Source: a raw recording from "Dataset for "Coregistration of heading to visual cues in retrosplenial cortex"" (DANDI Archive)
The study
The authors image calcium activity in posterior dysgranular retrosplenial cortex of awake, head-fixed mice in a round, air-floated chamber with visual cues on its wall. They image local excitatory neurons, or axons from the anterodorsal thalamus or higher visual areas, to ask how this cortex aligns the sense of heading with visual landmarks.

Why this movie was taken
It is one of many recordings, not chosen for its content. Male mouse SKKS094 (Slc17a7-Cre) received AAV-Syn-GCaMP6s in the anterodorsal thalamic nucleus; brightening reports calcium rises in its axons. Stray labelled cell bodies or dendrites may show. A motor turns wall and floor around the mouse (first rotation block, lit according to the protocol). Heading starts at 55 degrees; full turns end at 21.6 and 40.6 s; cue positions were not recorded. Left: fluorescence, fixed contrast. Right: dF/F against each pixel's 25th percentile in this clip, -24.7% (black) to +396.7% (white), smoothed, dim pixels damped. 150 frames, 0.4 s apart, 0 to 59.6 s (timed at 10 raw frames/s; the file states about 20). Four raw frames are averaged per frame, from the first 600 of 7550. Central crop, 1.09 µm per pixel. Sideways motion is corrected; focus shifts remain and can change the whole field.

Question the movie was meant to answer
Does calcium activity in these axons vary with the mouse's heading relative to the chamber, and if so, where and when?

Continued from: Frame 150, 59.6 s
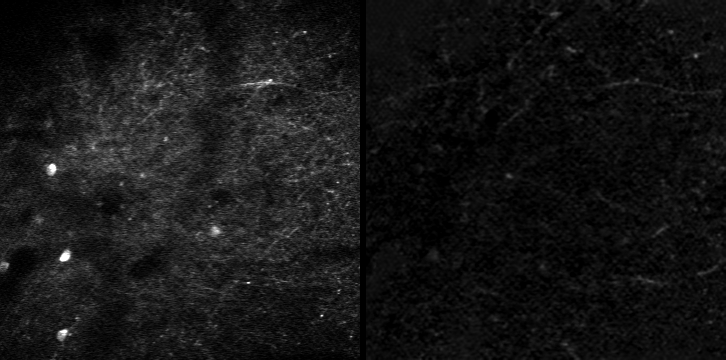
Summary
Anterodorsal thalamic axons bring the head-direction signal into retrosplenial cortex, where spikes admit calcium into fibres and boutons. With the head fixed, cues and perhaps stepping must update the code. Over this minute small, changing sets of axons rose within about 0.4–0.8 s and mostly faded over 1–3 s, as GCaMP6s would after bursts.

A trunk-centred group at the right dominated from about 1 to 5 s, then quieted. Diagonal fibres beside a dark gap followed, strongest at 6.4–8 s. Sparser episodes ran to a lull near 17 s. The diagonals returned at 24.4–28 s, and more weakly at 32.4 and 34.4 s. From 37 to 50 s activity alternated quickly. A large forked group, not seen before, fired near 53 s and was almost silent by 59.6 s. Focus drifted throughout: a central cell body bright in the first seconds was nearly gone by 17 s and never returned, while others came into view. Faster focus shifts also shaped the sequence.

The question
This movie answers it partly, and weakly. Thalamic axon activity clearly changes during rotation, but its dependence on heading is not established. The best support is the diagonals beside the lower dark gap, which peaked at 6.8 and 26.4 s, at headings of about 143 and 148 degrees. Branches around the left dark gaps repeated at 27.2 and 45.6 s, again at similar headings. Activity patterns were overall slightly more alike about one turn apart than at other lags over half a turn.

Against tuning, the diagonals also appeared near 260 and 300 degrees and were absent at 43.6–46 s, and the left-gap branches flared at several other headings. The fibres of 13.6 s did not return at 32–33 s, and the forked group was not evident a turn earlier, at 34 s. The trunk's group did not recover near 23–25 or 42–44 s, but the drifted plane makes that absence uninformative. In mice the anterodorsal code often follows rotated cues slowly or incompletely [PMC10932540], so chamber heading may not equal the internal heading. Three turns cannot settle this.

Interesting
The trunk's group was strong only in the first seconds, partly while the chamber nearly stalled. It may have responded to arousal or motion onset rather than heading, although drift probably carried it out of focus. My confidence is low. Repeated rotation starts with pupil and running records, imaged in a volume, would test this.

Boutons at the lower right stayed bright from about 44.8 to 52 s, through some 145 degrees, while those further up dipped and recovered. They may be weakly tuned, or their calcium may clear slowly. My confidence is low to moderate. Bouton-by-bouton tuning curves over many turns, with a faster indicator, would separate these.

Near 53 s, connected-looking processes rose together, but by 56.0 s the horizontal fork kept more than half its peak and the vertical branch about a quarter. The fork could be a stray dendrite, or two cells may merely cross there. I am fairly sure of the different decay, unsure of its cause. Three-dimensional tracing, a static red label to correct for focus, and histology for dendritic spines would decide.

